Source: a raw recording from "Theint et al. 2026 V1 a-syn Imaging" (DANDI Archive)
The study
The authors inject primary visual cortex (V1) of Thy1-jRGECO1a mice with alpha-synuclein pre-formed fibrils, which seed aggregates like those of Lewy body dementias, or with a control solution, and image the awake mice through a cranial window over the following months.

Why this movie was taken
It is one of many recordings collected to compare spontaneous and visually evoked activity; it was not chosen for what it shows. Awake head-fixed mouse 973, 4 months after injection; fibrils or control is not stated. Upper layers of V1, depth not given. Left panel: jRGECO1a fluorescence (brightens when neurons and their processes fire; does not report aggregates), fixed contrast. Right panel: same field, dF/F against each pixel's 30th percentile in this clip, black 0% to white +65%; its faint flickering grain is photon noise. By protocol, gratings in one of 8 directions were shown to the opposite eye for 1 s, with 3 s gray between; onsets and directions are not in the file. The clip is a 59.6 s excerpt, 150 frames about 0.4 s apart, each averaging 4 raw frames (10 Hz). Rigidly aligned; motion in depth remains; bleaching not corrected. Pixels 1.1 µm, each panel about 410 µm wide.

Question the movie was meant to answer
Which cells or processes in this field change in fluorescence while gratings are shown, when, and how strongly?

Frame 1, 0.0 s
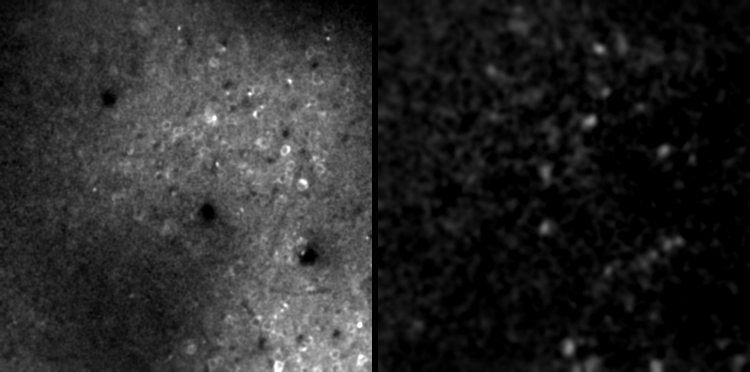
The field is the upper layers of V1, where neurons expressing jRGECO1a, in Thy1 lines mostly excitatory pyramidal cells, sit in a glowing neuropil of dendrites and axons. Many somata appear as rings because the sensor fills the cytoplasm and is largely kept out of the nucleus. The round dark gaps are probably blood vessels crossing the plane, and the small bright puncta could be processes cut in cross-section or sensor accumulated in lysosomes. Spiking opens voltage-gated calcium channels; calcium binds the sensor, which brightens quickly and, in Thy1-jRGECO1a lines, loses half its signal in only about 0.11 to 0.18 s once firing stops [PMC6181368]. In mouse V1, a grating typically recruits a sparse, direction-tuned subset of neurons, while running and arousal shift the whole population. Fibril-seeded aggregates might alter this, but the sensor cannot show them and this animal's treatment is not stated.

At this moment the network is mostly quiet. A handful of scattered somata stand modestly above their baselines, several coinciding with rings in the raw image, while neuropil shows no clear field-wide rise. A faint beaded streak beside the lower-right vessel may be an active dendrite, though slight tissue motion could produce it. One frame cannot tell whether these signals are rising or decaying, or whether a grating is on.

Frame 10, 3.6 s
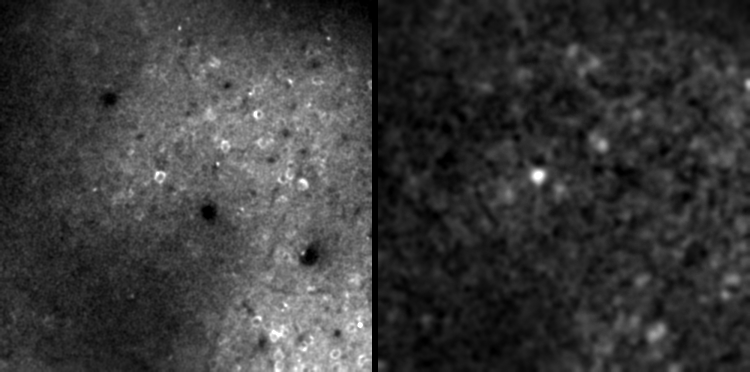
A small scattered group of neurons fires together soon after the start, the field then dims, and a different cell takes over. By 0.4 s several somata, including one in the right half and one in the upper left-centre, stand 40 to 55% above baseline. The right-half soma reaches the display limit at 1.2 s, when a second, toward the upper middle, joins it. Both are nearly gone by 1.6 s, a fall the sensor can follow when spiking stops. Vessels, the dark capillary-like line and the bright puncta keep their outlines, so these cells most likely dim in place. Part of the streak noted earlier stays lit beside the lower-right vessel to about 1.2 s, which suits an active dendrite.

From 1.6 to 2.4 s the whole field sinks to about 14% below baseline, nearly evenly, then climbs to about 11% above it by 3.6 s. Less shared input to the neuropil could do this, but so even a change could also come from excitation or from absorption by blood. At 3.6 s a neuron left of centre appears abruptly as a bright ring, probably a burst of spikes. No grating response can be assigned yet.

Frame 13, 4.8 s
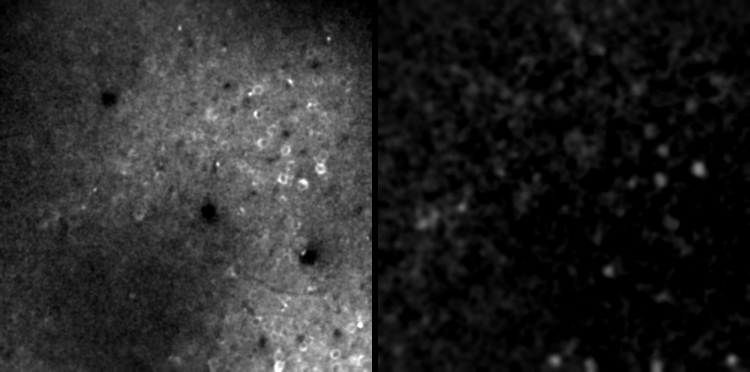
Activity passes from one neuron to others as spike bursts start and stop. The neuron left of centre holds its high signal for two frames (3.6 and 4.0 s), then falls to the level of the surrounding neuropil by 4.4 s. Just then two somata in the right half rise together, to about 50%; one is lost by 4.8 s, while the other dims but still stands out as a bright ring. Each of these falls, within 0.4 s, is within reach of jRGECO1a once spiking ends, and the vessels and capillary-like line stay equally sharp, so cells sliding out of the plane are not needed to explain the exchange.

The right-half pair fires about 4 s after the first group, which is the interval between gratings. The cells differ, as they would if the two gratings drifted in different directions, but two rounds are too few to tell this from chance. By 4.8 s the neuropil has fallen from about 10% above baseline to near it, so the brief rise in shared input has ended. No grating response can be assigned yet.

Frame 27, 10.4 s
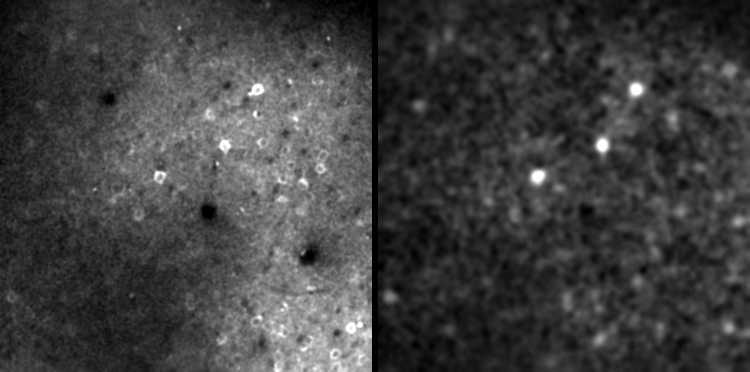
Three neurons in the middle and upper part of the field reach the display limit together at 10.4 s, having begun to rise at 10.0 s from the quiet of 9.2 to 9.6 s. All three had brightened before, around 3.2 to 4.0 s, and all show rings in place, so bursts of spikes in resident cells are the best explanation. They may share input or connections.

Before this, activity passed between different cells: one left of centre at 6.4 to 6.8 s, a scattered group at 7.6 s, then from 8.0 to 8.8 s another set that includes the right-half soma active at 0.4 to 1.2 s, an upper-middle soma and a strong neuron at the lower edge. This set comes about 4 s after the pair at 4.4 s and 8 s after the first group, so it fits the grating interval. The trio, starting about 2 s later, does not, and is more likely spontaneous or driven by something other than a grating's onset.

The neuropil is raised at 6.4 to 8.4 s and again now, but low at 5.2 and 9.2 s, so shared input also waxes and wanes.

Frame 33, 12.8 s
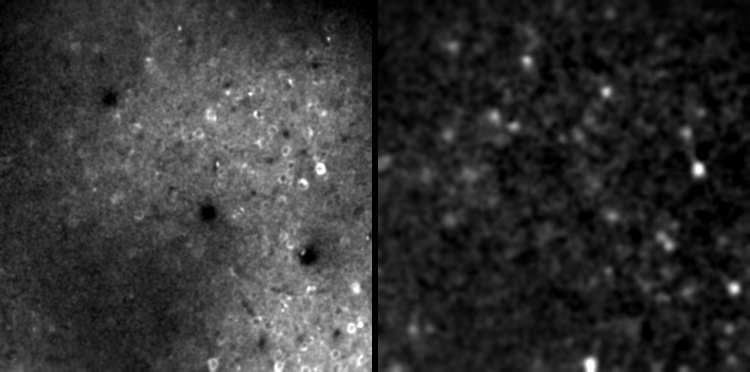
Activity passes from the middle trio to different neurons nearer the right and lower edges. The trio's members stop firing separately: the middle one dims over 0.8 s, the left one stays bright to 11.2 s and falls by 11.6 s, and the top one dips, fires again at 11.2 s, then fades. A neuron left of centre joins at 11.2 s. A bright punctum touching the top cell and the dark gaps beside the left one do not change as these rings fade, so the cells are losing calcium rather than leaving the plane.

From 12.0 to 12.8 s a new set brightens. The strongest, at the right, is the cell that fired at 4.4 s and holds near the display limit for two frames; a faint thread leading from it may be a dendrite. Others near the lower-right and lower edges and in the upper field rise with it.

The new set is the fourth to appear at a 4 s interval, each lasting about 1 s, the length of a grating, so visual drive is now a good explanation. The trio fell between two of these sets, in what would be the gray period. Neuropil declines only slightly meanwhile, arguing against population-wide arousal.

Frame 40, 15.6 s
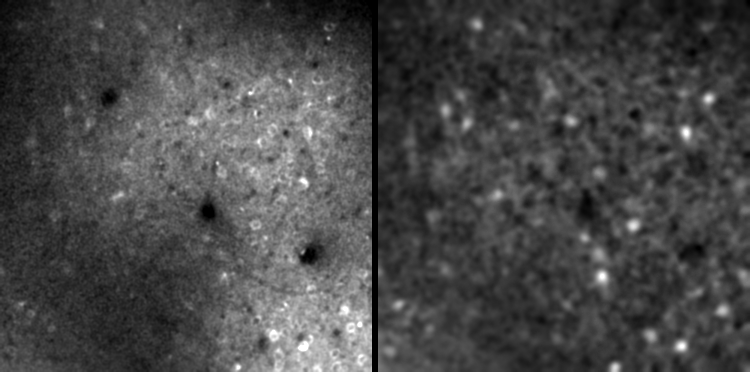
The evenly spaced set of neurons falls silent, single cells fire, and then the whole network rises. At 13.2 s the strong neuron at the right has returned to an ordinary ring, within one frame of its peak, as the sensor can do when a spike burst ends. The possible dendrite fades with it, as a process of the same cell would. Neuropil has meanwhile settled to about baseline across the field.

Isolated cells then fire in turn: one in the upper right half at 13.6 s and one just above the central vessel at 14.0 s, neither with a field-wide rise. From 15.2 to 15.6 s neuropil climbs from about 9% to 17% above baseline, the highest so far, and several scattered somata brighten, among them the right-half soma that fired at 0.4 to 1.2 and 8.0 to 8.8 s.

Neuropil highs near 3.6, 7.6, 10.4 and now 15.6 s are only loosely 4 s apart. The short-lived sets of cells keep better time than the neuropil, and this rise starts slightly before the next set is due. Arousal or running could be adding a broader input.

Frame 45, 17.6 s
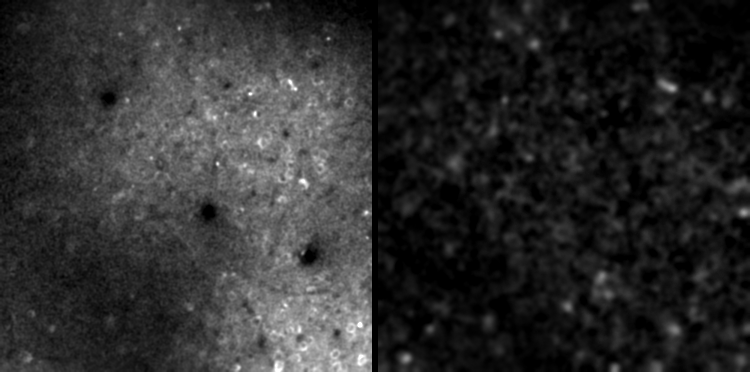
The network holds its highest activity so far for about 1.2 s, with neuropil 15 to 19% above baseline from 15.6 to 16.8 s, then loses most of the rise within 0.4 s. The next evenly timed set of cells fires on top of it: the soma at the right, which also fired at 4.4 and 12.4 to 12.8 s, is bright from 16.0 to 16.8 s, and the lower-edge neuron exceeds the display limit at 16.4 and 16.8 s. Both go quiet soon after. This repeats the roughly 1 s duration of the earlier sets and strengthens the case that a grating drives them.

A loose cluster of small signals above and left of centre persists in place to 17.2 s, compatible with calcium transients in somata or dendrites. An upper-middle soma builds from 16.4 to 16.8 s and is nearly lost by 17.2 s, as a brief burst would be.

The field-wide fall at 17.2 s leaves vessels and capillaries as they were, so it probably reflects less shared input, or a change in overall brightness, rather than tissue movement. At 17.6 s the field is still about 4% above baseline. The broad rise may be arousal added to the visual response, but no behaviour is recorded.

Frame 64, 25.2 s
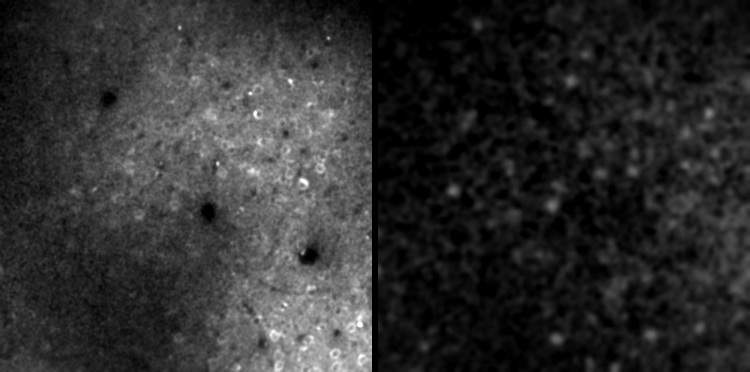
The network falls quiet twice, and between these lows the evenly timed sets of neurons fire again. Neuropil is low from 18.0 to 19.2 s. Around 20.0 to 20.8 s the right-half soma of the first group and the lower-edge neuron brighten together, 4 s after the previous set. A different cell, in the upper middle, then fires hard from 21.2 to 22.0 s although neuropil is near baseline, so its burst is its own rather than a share of a population rise.

By 22.8 s almost everything is at or below baseline, about 8% down. At 23.6 s a soma just above the central vessel gives one of the strongest transients so far, well past the display limit, and is fading by 24.0 s. At 24.0 to 24.8 s the next set follows: the right soma and a companion in the upper right half, the same two that rose at 4.4 s, together with cells near the lower and right edges that fired at 12.4 to 12.8 s.

The sets keep a 4 s beat even where neuropil does not, since neuropil is raised at 25.2 s. Partly different cells in successive sets would suit gratings of different directions.

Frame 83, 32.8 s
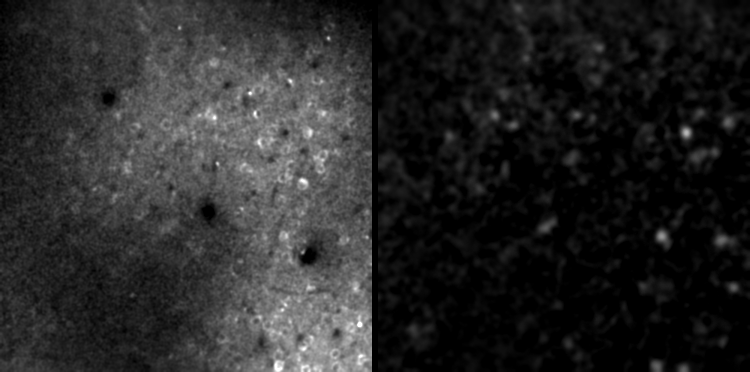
The clearest activity is a strong calcium transient in the neuron at the lower edge. It exceeds the display limit at 28.4 and 28.8 s and is already down to a weak signal at 29.2 s, so a burst of spikes that stops is the best explanation. It also fired near 8.4, 16.4 and 20.4 s, and now does so at the same point of the 4 s beat, about 1 s long like a grating. A weaker set of the same kind appears at 32.0 to 32.8 s, with somata in the upper left-centre and right half.

Other cells fire between these sets. Several in the upper half and left of centre brighten at 25.6 to 26.0 s, and the soma just above the central vessel fires at 27.6 s and past the display limit at 30.0 and 30.4 s. Its ring is faint when it is silent, but a bright punctum beside it stays put, so it is firing repeatedly rather than moving.

Neuropil is below baseline at 26.4 to 27.2 s and, more deeply, at 29.2 to 29.6 s, about 9% down just after the lower-edge neuron stops. These lows are not a regular rhythm on their own; the timing of the responding cells is steadier.

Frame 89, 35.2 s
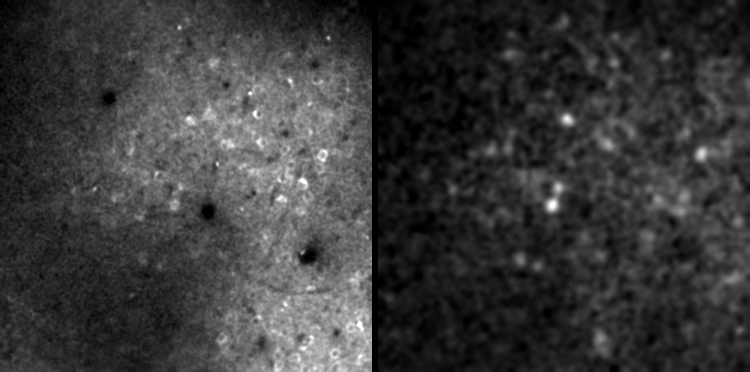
The network sinks, flickers and then rises, while different single neurons fire. The field falls to about 13% below baseline at 33.6 s, partly recovers at 34.0 s, dips to 9% below at 34.4 s and reaches 11% above by 35.2 s. The falls affect all parts of the field almost equally while vessel and capillary outlines hold, so shared input or overall brightness changes more plausibly than the depth of the plane; the frames do not separate those two.

Within this, cells fire individually. One right-half soma stands out at 33.2 and 34.4 s and is weaker at 34.0 s, although its ring is still there. An upper-middle soma, the middle member of the trio at 10.4 s, is bright at 34.0 s while neuropil is low, so it probably bursts on its own. A neighbour is weak at 34.0 s and builds through 34.8 to 35.2 s.

The final rise brings a neuron at the right and two adjacent spots left of the central vessel, probably active as part of a broader increase in input. It begins about 2 s after the last evenly timed set, between gratings if that beat is theirs, so it is not a prompt response to a grating's onset.

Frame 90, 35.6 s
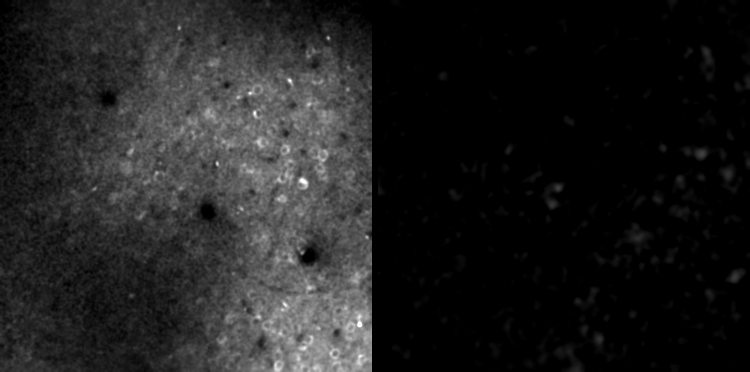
The brief raised state ends: within 0.4 s the field drops from about 11% above baseline to about 4% below, and the cells that rode on it dim too. In Thy1 lines jRGECO1a loses half its signal in under 0.2 s [PMC6181368], so neurons and neuropil that stop firing together could produce this fall. Vessels, capillaries and neighbouring rings keep their outlines, so tissue moving in depth is not needed, although a general change in brightness cannot be excluded.

The upper-middle soma and the lower of the two spots left of the central vessel lose their signals; both are faint at rest, so they sink into the surrounding neuropil. Meanwhile a right-half ring looks clearer than at 35.2 s with little rise in dF/F. Its own fluorescence has changed little, and it probably stands out because the neuropil around it has dimmed.

The neuron at the right keeps its ring and a faint residual signal, as expected while calcium clears. This drop follows a rise that did not match the 4 s beat, so it is not evidence about a grating either way.

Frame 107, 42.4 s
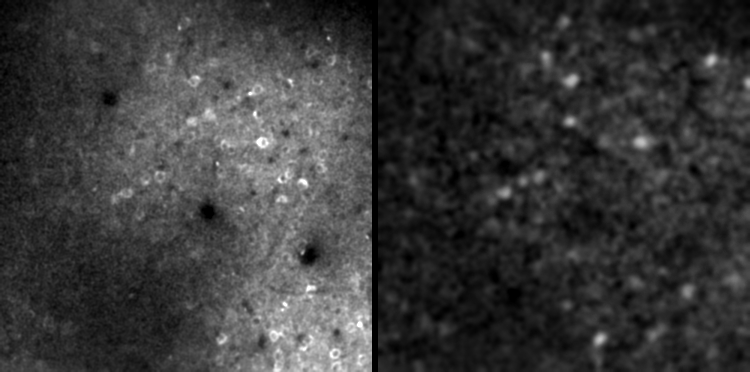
Small sets of neurons fire hard one after another before the neuropil rises field-wide. Two sets keep the 4 s beat: the right soma with others at 36.4 to 36.8 s, then at 40.4 s the lower-edge neuron and an upper-middle soma, both at the display limit, with the right-half soma of the first group. Neither spreads to the whole network, as expected of tuned cells answering a grating.

Other strong events fall between. At 38.0 to 38.8 s a soma just above the central vessel stays active, one near the right vessel peaks, and a neuron left of centre exceeds the limit at 38.8 s. At 41.2 s two right-half somata fire together past the limit and are largely dim again by 41.6 s, showing that the sensor can follow a burst's end within one frame. The right one neighbours the cell active at 36.4 s. A neuron toward the lower edge then fires at 41.6 and 42.0 s.

At 42.4 s neuropil is about 10% above baseline, and several upper-field and left-of-centre somata brighten with it. This broad rise comes about 2 s after the last set, so it more likely reflects spontaneous or arousal-related input than a grating's onset.

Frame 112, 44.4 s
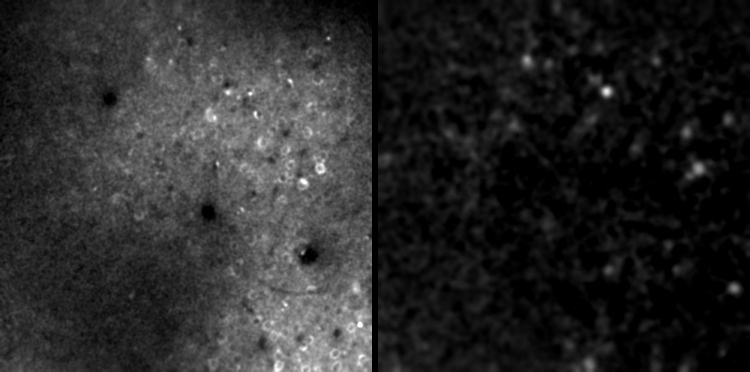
The raised state eases, and then a familiar group of neurons fires. Neuropil falls from about 10% above baseline at 42.4 s to 4 or 5% by 43.2 s and stays slightly raised to 44.0 s, so the network winds down rather than collapsing. The upper-middle soma loses its signal by 42.8 s and the row left of centre by 43.2 s. A bright soma nearer the middle returns to a plain ring at 42.8 s. All these falls are within the speed of jRGECO1a, and the structures around them are unchanged, so the cells have most likely stopped firing.

From 44.0 to 44.4 s a compact spot beside a small dark vessel is bright, with the right-half neuron at 44.4 s and weaker cells in the upper field and toward the lower and right edges. Much the same group fired at 12.0 to 12.8 s, and it reappears on the 4 s beat. The interval of about 32 s is eight trials, the number of directions in the protocol. If the directions repeat in a fixed order, this would be the same grating answered by the same tuned neurons. Neuropil is near baseline meanwhile, so the response is sparse.

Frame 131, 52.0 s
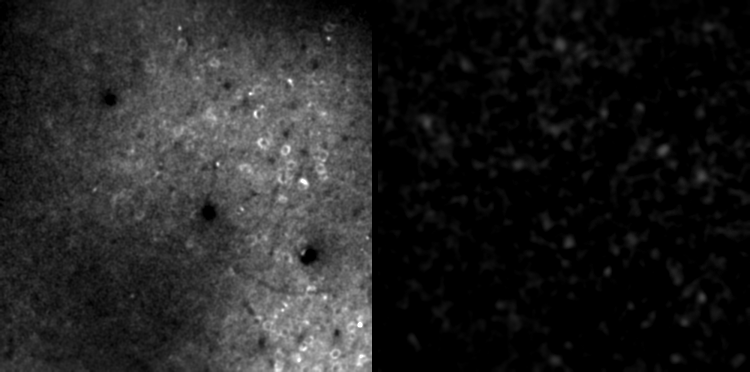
The network goes quiet, recovers, and a strong set of neurons fires on the 4 s beat. Neuropil is lowest from 45.2 to 46.0 s, about 7 to 11% below baseline, while many cells remain visible as rings. It is about 8% above baseline by 46.8 s, when an upper-right soma, one left of centre and a spot beside the central vessel stand out. The upper-right cell's ring has faded by 48.0 s, but the bright punctum touching it has not changed, so it has stopped firing rather than left the plane.

The clearest response is at 48.4 to 48.8 s: the right soma exceeds the display limit and the lower-edge neuron rises with it, as both did at 16.4 s, 32 s or eight trials earlier. No comparably strong set appears at 52.0 s, although a grating would be due, so not every trial engages these cells.

Other neurons fire in between. At 50.8 s one just above the central vessel and one in the right half brighten to about 40 to 45%, and at 51.2 s a neuron near the right edge reaches the limit while two left of centre join. Nearly all are quiet by 52.0 s, as brief bursts would be.

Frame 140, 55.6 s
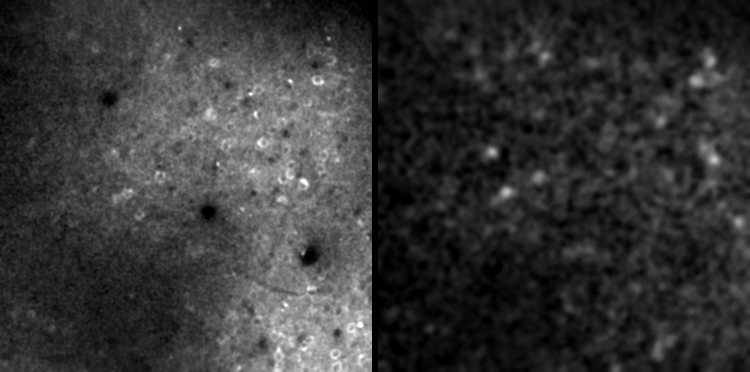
The field sinks and then recovers within 0.8 s as one neuron fires strongly. At 52.8 s an upper-middle soma, another below it and a cluster near the lower edge, including the lower-edge neuron, stand out against low neuropil; most are lost by 53.2 s, as a brief burst would be. Their timing fits the 4 s beat, weakly on this trial. The low at 53.6 s, about 10% below baseline, is similar to that at 45.2 s.

By 54.4 s neuropil is about 7% above baseline, and a soma left of and above the central vessel gives the strongest transient of the clip so far, at least twice its resting fluorescence. It is the left member of the trio at 10.4 s. A faint ring is already there at 54.0 s and an ordinary one remains at 55.6 s, so this is a large spike burst in a cell that stays in the plane. It comes about 2 s after the expected grating, as the trio did, so this cell seems to favour the gray period.

A second soma near the lower-right vessel fires with it and fades by 55.2 s. Neuropil stays up while activity shifts to other cells, including a right-half soma at 54.8 to 55.2 s and others at the upper right and left of centre.

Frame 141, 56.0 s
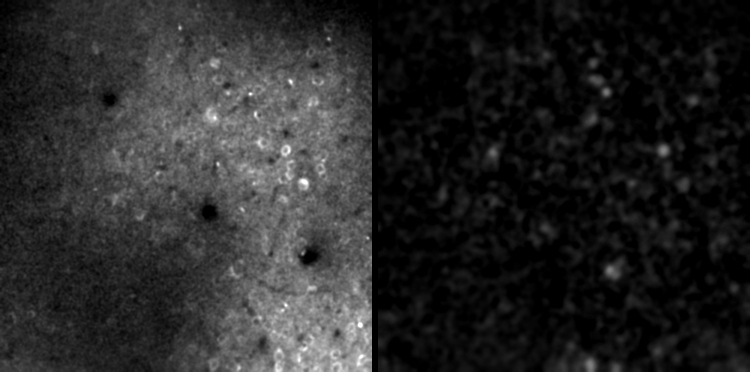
The raised state eases within 0.4 s as firing shifts to other cells. Neuropil falls from about 9% above baseline to about 2% above, so much of the rise ends but the network is not silenced. The fall is within the speed of jRGECO1a, and the capillary-like line and vessels keep the same contrast, so the plane has probably not moved.

The upper-right soma loses its signal and keeps a weaker ring, and the pair left of centre dims, as cells do when a burst ends. Two others now stand out weakly, one in the right half and one between the two large lower vessels. The right-half cell has a persistent ring and has flickered several times before, so modest firing is likely. A bright soma beside it stays in view with little dF/F, so its brightness is not evidence of new firing.

This frame falls where the next evenly timed set is due, 4 s after the small one at 52.8 s or slightly before. No strong member of that set has risen yet, so one frame cannot show whether a grating is driving these cells.

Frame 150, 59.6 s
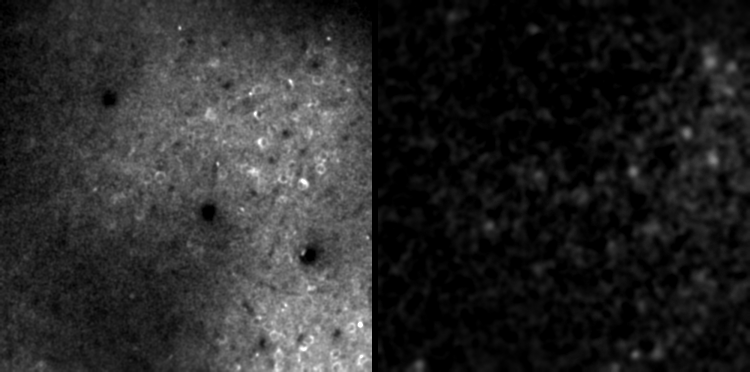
A group of widely separated neurons fires together on the 4 s beat before the network drops into a long quiet. At 56.4 s one in the right half, one at the lower edge and another in the upper right half are at or near the display limit, with weaker cells toward the right edge and in the upper field; the first two remain past it at 56.8 s. Most of these fired together at 24.0 to 24.8 s, 32 s or eight trials earlier, and several also at 12.0 to 12.8 s. A set of neurons tuned to the same grating direction is the best explanation.

At 57.2 s the two strong cells keep their rings and a residual signal although the field has fallen to about 8% below baseline. This is how calcium transients would fade in cells that stay in the plane. The low lasts to 58.4 s while small signals pass between cells, as after several earlier sets; it could be suppression following the grating or a general change in brightness.

Neuropil recovers by 58.8 s and favours the right side at 59.6 s, where a few somata rise weakly. The clip ends with responses that keep the grating interval, though the directions themselves are not recorded.

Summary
Neurons in upper V1 fire in brief bursts. Spikes let calcium in, jRGECO1a brightens in the soma, and the neuropil reports the summed activity of surrounding dendrites and axons. Here two kinds of activity alternate. Every 4.0 s, a sparse set of neurons brightens for about 1 s (0 to 1.2 s, 4.0 to 5.2 s, and so on), with some cells shared and others changing from round to round. Between rounds, other neurons fire: a trio in the middle and upper field (10.4 s), a soma above the central vessel (23.6 and 30.0 s), a right-half pair (41.2 s) and one left of the vessel (54.4 s, at least +120%).

The field also dims and brightens as a whole, with lows near 2.4, 22.8, 29.6, 33.6, 45.2, 53.6 and 57.2 s. Many drops take 0.4 s, which is not too fast: half-decay in Thy1-jRGECO1a lines is about 0.11 to 0.18 s [PMC6181368]. Vessels, capillaries and rings keep their outlines between the darkest and brightest frames, so motion in depth explains little of this; a small shift cannot be excluded.

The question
Largely yes. Of 150 variable spots in the field, mostly somata, about half follow a 4.0 s cycle and almost none follow 3.2, 3.6, 4.4 or 4.8 s. Two other grating recordings show the same rhythm, one from this mouse and one from another, and a black-screen recording of this mouse does not. In this mouse's other 4-month grating recording, the responses also fall at the same point of the cycle when counted from that recording's start. Gratings therefore almost certainly drive these cells, although the onsets are inferred.

About 40 spots brighten and a similar number dim relative to surrounding neuropil while the grating is probably on. The right soma responds strongly in seven of fifteen trials (near 4.4, 12.8, 16.4, 24.4, 36.4, 48.4 and 56.8 s), rising about 40 to 70%, and weakly or not at all in most others. The lower-edge neuron, strong near 8.4, 16.4, 20.4, 28.4, 40.4 and 48.4 s, and a right-half soma, near 0.8, 8.4, 20.4 and 40.4 s, respond on other subsets of trials. Neuropil follows the cycle weakly, from about +3% early to -5% just after the expected grating. Directions are not recorded, so no cell's preferred direction can be named.

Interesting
1. Response patterns resemble each other most at a gap of eight trials (32 s), as at 12.8 and 44.4 s, 16.4 and 48.4 s, or 24.4 and 56.4 s. This recurs in the other 4-month grating recording of this mouse. The eight directions probably repeat in a fixed order and the cells are tuned to them. Confidence is moderate to high. Test: compare with the stimulus log.

2. One right-half soma stays bright throughout with almost no dF/F. It could be strongly expressing, contain sensor accumulated in lysosomes, which raises baseline and lowers responses [PMC4846379], or have chronically raised calcium. Confidence in its steadiness is high, in its cause low. Test: follow it across sessions, then do histology, including phosphorylated synuclein.

3. Some neurons, including the trio, fire mainly between gratings, and the field tends to dim about 1.5 s into each cycle. Gratings may suppress some cells and leave a brief network suppression behind, but running, pupil changes, blood absorption or excitation could shape the field-wide part. Confidence is moderate for the cells and low for the field. Test: align running, pupil size and a calcium-insensitive channel to grating onsets, with gray-screen controls.

